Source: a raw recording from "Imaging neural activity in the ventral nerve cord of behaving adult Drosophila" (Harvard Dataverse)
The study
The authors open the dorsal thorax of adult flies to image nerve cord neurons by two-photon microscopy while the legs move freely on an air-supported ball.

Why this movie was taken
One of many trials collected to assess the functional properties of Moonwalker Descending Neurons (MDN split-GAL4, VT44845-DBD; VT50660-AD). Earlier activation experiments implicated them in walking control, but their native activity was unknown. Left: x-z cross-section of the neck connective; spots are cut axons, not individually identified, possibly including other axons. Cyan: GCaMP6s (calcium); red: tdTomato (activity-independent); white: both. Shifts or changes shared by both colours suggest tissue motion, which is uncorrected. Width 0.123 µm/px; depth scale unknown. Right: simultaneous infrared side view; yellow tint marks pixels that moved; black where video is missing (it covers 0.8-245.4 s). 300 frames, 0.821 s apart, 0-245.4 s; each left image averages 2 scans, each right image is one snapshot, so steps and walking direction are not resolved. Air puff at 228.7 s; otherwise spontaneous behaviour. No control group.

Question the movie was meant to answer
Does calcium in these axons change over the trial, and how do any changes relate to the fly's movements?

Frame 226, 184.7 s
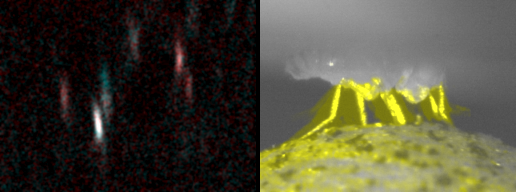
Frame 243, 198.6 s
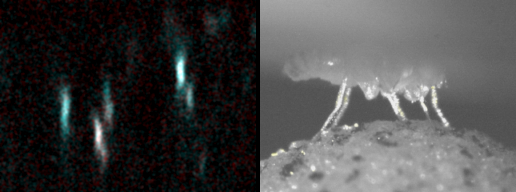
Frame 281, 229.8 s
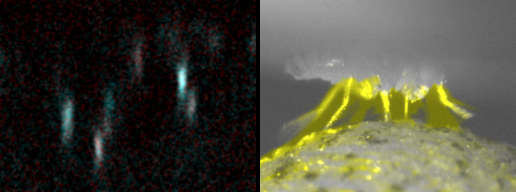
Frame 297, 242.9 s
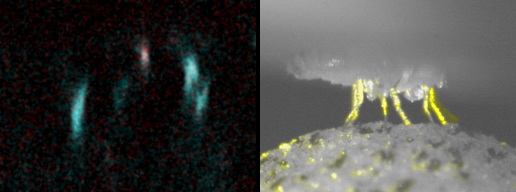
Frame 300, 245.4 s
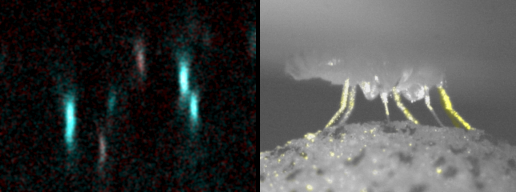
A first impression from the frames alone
Calcium stays high through standing and hind-leg grooming, although it is low during most walking. Seen: from about 198 to 215 s these three axons are strongly GCaMP6s-dominated. The hind legs sweep and rub beneath the abdomen from about 206 to 213 s while the other legs stay planted and the ball hardly moves. During most walking the same axons are tdTomato-dominated. Inference: the low state goes with whole-body walking rather than leg effort or tissue motion. This is unexpected for a line chosen for backward-walking neurons and would fit a role in withholding forward walking. Known from other work: MDNs contact Pair1 neurons, whose activation halts forward walking but spares grooming. This trial has one grooming bout.

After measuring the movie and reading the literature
Moonwalker-line axons stay active in some standing pauses
In one fly, nerve fibres labelled by a backward-walking driver line were mostly quiet during walking and clearly more active in four of six standing spells, including one with hind-leg grooming, but a third fly with many pauses showed no such rule.

Moonwalker descending neurons are known as a command for walking backward. The question is whether axons labelled by their driver line are active when a fly simply stands and grooms its hind legs.

The negative results come first. Ball direction, cell identity and silencing, which a walk-withholding role would need, cannot be tested here. Consistency could be tested and came out against such a role: in fly3 only 3 of 18 pauses rise above the walking upper quartile and 0 of 5 front-leg grooming bouts do; calcium is unrelated to ball motion there (r=-0.01, p=0.94). In the main trial 2 of 6 stands are not clearly raised; the pause at frames 201-209 is essentially at walking level.

What is seen in the main trial is nevertheless real. In three axons the calcium-to-reference ratio is about 0.6 in walking, 1.8-2.7 in the stand from about 198 s, unchanged while the hind legs rub beneath the abdomen, and declining afterwards. Four of six stands are raised in all three axons. The reference colour hardly changes, a ventral axon in the same section keeps a constant ratio, and box size does not matter. Ratio and ball motion correlate at about -0.5, beyond every circular shift, and at -0.40 without the last 60 frames. These images are single optical sections averaged over two scans, so projection and averaging are unlikely to create a colour-specific change.

Grooming itself does nothing detectable: 2.69 before, 2.72 during, in one bout. It shows only that vigorous hind-leg movement need not lower calcium. Walking is not always low either: the ratio reaches 2.0-2.3 with the fly moving at frames 290-296, and 4 of 8 rises occur in continuous movement.

A second fly agrees in sign over two trials (r=-0.23, -0.29), with one multi-frame stand in each.

The best reading is a shared slow state, recruited in some stops. In the main stand it climbs for 5-7 s after the ball stops, which suggests sustained firing more than residue of a last backward step; this is inference. Bracing or readiness to retreat would fit; cause and mechanism are untested.

The nearest paper, the source, reports transients before backward walking, detected from the derivative, which does not score sustained levels. Brake neurons are likewise recruited in only some halts, and Pair1, a partner of these neurons, stops forward walking while sparing grooming. What is left as new is a sustained level in some stands of one fly. The deciding test is to compare pauses following backward and forward ball rotation across all trials.

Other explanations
1. Backward steps or pushes at stops, with residue (about 25%). For: the paper links MDN events to brief backward walking; rises start in the last moving frames. Against: the signal climbs for 5-7 s with the ball still. Direction test could not be run: frame-to-frame ball correlation was mostly 0.2-0.5 during movement.

2. Active axons are not MDNs, e.g. moonwalker ascending neurons, whose driver shares VT50660-AD and which signal pushing (about 10%). Against: the paper treats this line's axons as MDN. Not testable here.

3. Grooming-specific activity (under 5%). Against: no step at onset; fly3 front-leg grooming runs at 0.88, 0.49, 0.35, 0.29, 0.99 with a walking median of 0.79.

4. Tissue motion, focus, bleaching, clipping or display (under 3%). Against: tdTomato, ventral axon, box-size test, reversibility.

5. Slow waves unrelated to standing, coinciding with few bouts in one trial. For: fly3 shows slow waves at r=-0.01, p=0.94, and weakly positive 3 frames after movement (r=+0.18, nominal p=0.029, lag chosen after looking). Against: the main trial's circular-shift null rejects it, with and without the last 60 frames. Open across flies.

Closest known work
Nearest: PMC6197219 (opened passages). Same: line, preparation, correlated axons, activity tied to locomotor state. Differs: transients at backward walking. Left as new: a sustained raised level in 4 of 6 stands of one fly, unchanged through one hind-leg grooming bout.

PMC11446846 (opened passages): BRK neurons are active in only a subset of halts, tied to ball-pushing or grooming, including hind-leg rubs. Differs: other neurons, grooming-locked, leg-specific; in the passages read MDN is an optogenetic walking driver.

PMC10076225 (opened passages): ascending neurons encoding rest; MANs encode pushing and backward walking. Differs: other cells.

PMC9605690 (opened passages): a very small fraction of descending neurons encode resting; none best explained by rare posterior movements. Differs: unidentified population.

PMC8298091 (opened passages): adult MDN-Pair1 partners; Pair1 activation arrests forward walking and spares small movements such as grooming. Differs: activation, no MDN recording during standing in the passages read.

PMC7710706 (opened passages): MDN activation drives hind-leg effectors. Differs: activation.

PMC13001486 (opened passages): gap junctions synchronise MDNs, consistent with covarying axons; my word search found no behaving-fly MDN calcium data.

PMC6097840 (abstract only, not opened): larval MDN activates backward and inhibits forward locomotion.

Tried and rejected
- Tissue motion: rejected by tdTomato and the ventral axon's flat ratio.
- Projection or averaging: each left image is one optical cross-section averaged over 2 scans, not a depth projection. Averaging can split or blur spots in walking but does so in both colours; boxes wide enough to keep split spots give the same result. The plane may meet slightly different points along an axon, which a ratio does not fully exclude.
- Excerpting: the whole 300-frame trial was used; without the last 60 frames r=-0.40. The choice of this trial could still inflate the effect.
- Clipping: works against the effect.
- Duplicate frames: none; minimum frame difference 8.96 grey levels.
- Ball direction: not recoverable.
- Calcium rising faster in standing than walking: no movie significant (p=0.36, 0.15, 0.14, 0.15), so the effect is in level, not rate.
- Stop-aligned rise: all 4 main stops go up on the three-axon mean, but the one at 201 is barely seen in the lone axon; fly3's 15 stops average near zero with both signs.
- Weak bar: all 6 main stands reach the walking median, including 201-209 only marginally (0.61, 0.72, 0.56 vs 0.61, 0.61, 0.56), so I used the walking upper quartile.

